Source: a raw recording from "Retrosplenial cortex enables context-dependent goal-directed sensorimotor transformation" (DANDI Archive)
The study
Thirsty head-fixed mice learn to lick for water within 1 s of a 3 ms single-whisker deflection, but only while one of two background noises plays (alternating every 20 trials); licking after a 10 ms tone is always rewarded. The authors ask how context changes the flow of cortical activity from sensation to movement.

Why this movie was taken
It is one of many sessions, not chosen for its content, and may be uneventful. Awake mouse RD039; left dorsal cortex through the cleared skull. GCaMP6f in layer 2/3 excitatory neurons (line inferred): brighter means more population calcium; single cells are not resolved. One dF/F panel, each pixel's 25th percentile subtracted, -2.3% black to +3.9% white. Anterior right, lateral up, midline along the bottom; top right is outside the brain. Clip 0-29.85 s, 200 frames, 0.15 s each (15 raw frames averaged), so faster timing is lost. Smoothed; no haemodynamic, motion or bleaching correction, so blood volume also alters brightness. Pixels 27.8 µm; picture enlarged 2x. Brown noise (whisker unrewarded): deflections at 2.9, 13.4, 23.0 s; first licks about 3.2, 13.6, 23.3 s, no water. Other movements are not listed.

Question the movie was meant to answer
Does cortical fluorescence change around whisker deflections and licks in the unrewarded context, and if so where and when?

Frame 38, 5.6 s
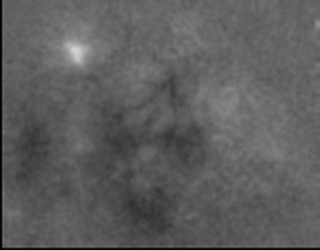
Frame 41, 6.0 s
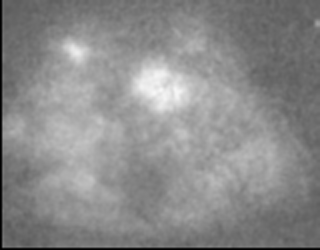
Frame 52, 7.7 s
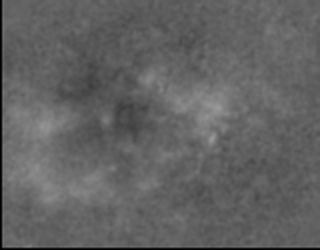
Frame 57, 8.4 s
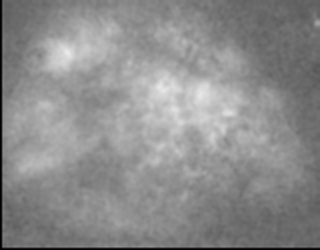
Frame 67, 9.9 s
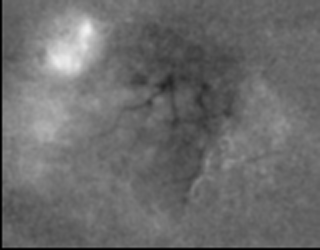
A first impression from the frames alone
Auditory-like population switches between one central spot and two flanking lobes. Frames: at 5.6-5.8 s the population fires as one compact spot. At 9.9, 12.8-13.2 and 25.5 s it fires as two lobes or a crescent, and by eye the earlier spot lies between those lobes. The notes record one or two lobes but not this geometry. Established: primary and anterior auditory fields in mouse have mirror-image frequency maps that meet at their high-frequency ends, so low frequencies excite two separated sites and high frequencies a merged one. Inference: the changing shape could report the changing frequency content of brown noise or of self-made sounds, which would make this a natural readout of the context cue. Spontaneous firing of neighbouring subfields could look the same.

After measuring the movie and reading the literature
Hearing area lights up as spot or lobes
In one 30-second clip of one awake mouse, a patch where hearing cortex is expected had 17 brief events, 6 centred on a small spot, 5 on two lobes flanking it and 6 in between; no other clip opened repeated the contrast, and nothing here can show that the shape reports sound.

Tests that would settle the meaning cannot be run here: there is no tone map of this mouse, no audio and no face video. Two that could be run came out against the strongest wording. Event shapes in the clip fit a single graded distribution better than two states (BIC 43.9 against 47.4), and the spot/two-lobe contrast recurs by the same rule in 0 of 5 other movies, including a second session of this mouse.

What is seen is narrower but real. During brown noise, a patch at the expected place of auditory cortex shows 17 brief events: 6 spot-dominant, 5 two-lobe and 6 intermediate. Three of the spot peaks belong to one strong episode at 5.4-6.45 s. Two-lobe frames form a pair often joined into a crescent. The spot lies 44% along the line between lobes, and unsubtracted profiles show a valley there in lobe frames and a peak in spot frames. The same arrangement of sites moved to 209 other places never gives more than 2 two-lobe events. Against this, raw brightness at the three sites is highly correlated (0.84-0.92), so the shape is a weighting on top of shared activity.

Averaging over 0.15 s could merge successive lobe activations. It cannot explain the spot, and fixed per-pixel offsets cannot reverse the pattern from frame to frame. Fast onsets, a quiet reference corner and 0 events in the calcium-insensitive clip argue against blood or movement.

The cause is untested. Only 1 of 17 events falls within a second of a whisker deflection. My preferred account, about 60%, is internally generated or state-related activity that recruits overlapping auditory subdivisions in graded mixtures. The nearest opened paper maps separate low-frequency spots for A1, A2 and AAF in awake mice (PMC11875052); another describes a centre area between A1 and AAF said not to respond to simple tones. A frequency readout of sound is about 15%: the noise is continuous, and C57BL/6 mice lose high-frequency sensitivity by about 2.5 months, while this one is listed as C57BL/6 and 122 days old. Whisking is also known to modulate auditory cortex.

The source paper treats A1 as one region, and the passages read do not describe this. What is left as new is a graded spot-or-lobes weighting without a listed stimulus, in one clip of one mouse. Searching was limited to open papers. I rate it a lead for full-session analysis with tone maps, not a finding about context or sound content.

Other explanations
1) One patch with varying gain and a moving peak, not separate subdivisions: about 15%. For: raw r 0.84-0.92 among sites and BIC for one component. Against: frame 40 has C high and lobes near background.
2) Frequency readout of brown noise or self-made sounds: about 15%. The decisive test (audio against frames) cannot be run. For: resemblance to mirror-image tonotopy. Against: the noise is continuous but events are sparse; C57BL/6 mice have raised 32-64 kHz thresholds by about 2.5 months and the file lists C57BL/6, 122 days, which weakens 'spot = high frequency heard'.
3) Movement- or arousal-related, non-acoustic drive: overlaps the best explanation. Spontaneous whisking modulates a subset of auditory cortical neurons. One spot event (frame 24, 3.45 s) follows the first whisker deflection and lick. Local-contrast C and lobe traces are nearly uncorrelated with other areas (r -0.07 to 0.18), but the subtraction removes shared signal, so this is weak evidence against it.
4) Patch is a non-auditory neighbour: about 7%.
5) Blood, vessels, motion or display: about 3%. Rises take one to two frames, the corner is quiet, the control has 0 events.

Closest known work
Nearest: PMC11875052 (opened, passages). Same: awake widefield, one patch containing several separate spots (A1, A2, AAF for low tones). Differs: evoked by tones. Left as new: the spot and lobe weighting during events without a listed stimulus, in one clip.
PMC12630032 (opened, passages): A1 and AAF maps separated by a centre area that many studies find unresponsive to simple tones; evoked.
PMC10298803 (opened, passages): before hearing, spontaneous bursts in isofrequency bands of inferior colliculus; not adult cortex.
PMC3714279 (opened, passages): tone and FM responses in several auditory fields; evoked.
PMC13326863 (opened, passages): spontaneous whisking modulates A1/AAF neurons; widefield used to find fields.
PMC9534770 (abstract only): awake ongoing assemblies differ from sound-evoked ones, a caution against reading sound content from ongoing shapes.

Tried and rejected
Discrete two-state switching: not supported (BIC, 6 of 17 intermediate, raw r 0.84-0.92). Strict repeat elsewhere: 0 of 5. Template matching across movies: not specific. Whisker locking: 1 of 17 events within 1 s of a deflection, three deflections only.
Processing: 15-frame averaging (0.15 s) could merge P and L firing in sequence into one 'two-lobe' frame, so simultaneity is shown only to 0.15 s; frames 171-172 and 66-67 keep the pair for two frames. Smoothing (0.8 px) is far below the 22 px lobe spacing. The per-pixel 25th percentile is a fixed offset, so it can bias valley depth but not reverse spot and lobes between frames. Clipping affects frames 171-172 but not 86. My surround filter lowers correlations; the valley is present without it. The 30 s excerpt limits counts and could have picked an unusual stretch.
Distance: 0.62 mm at the stated 27.8 um, held lightly because the field would then be only about 4.4 mm wide (inference).

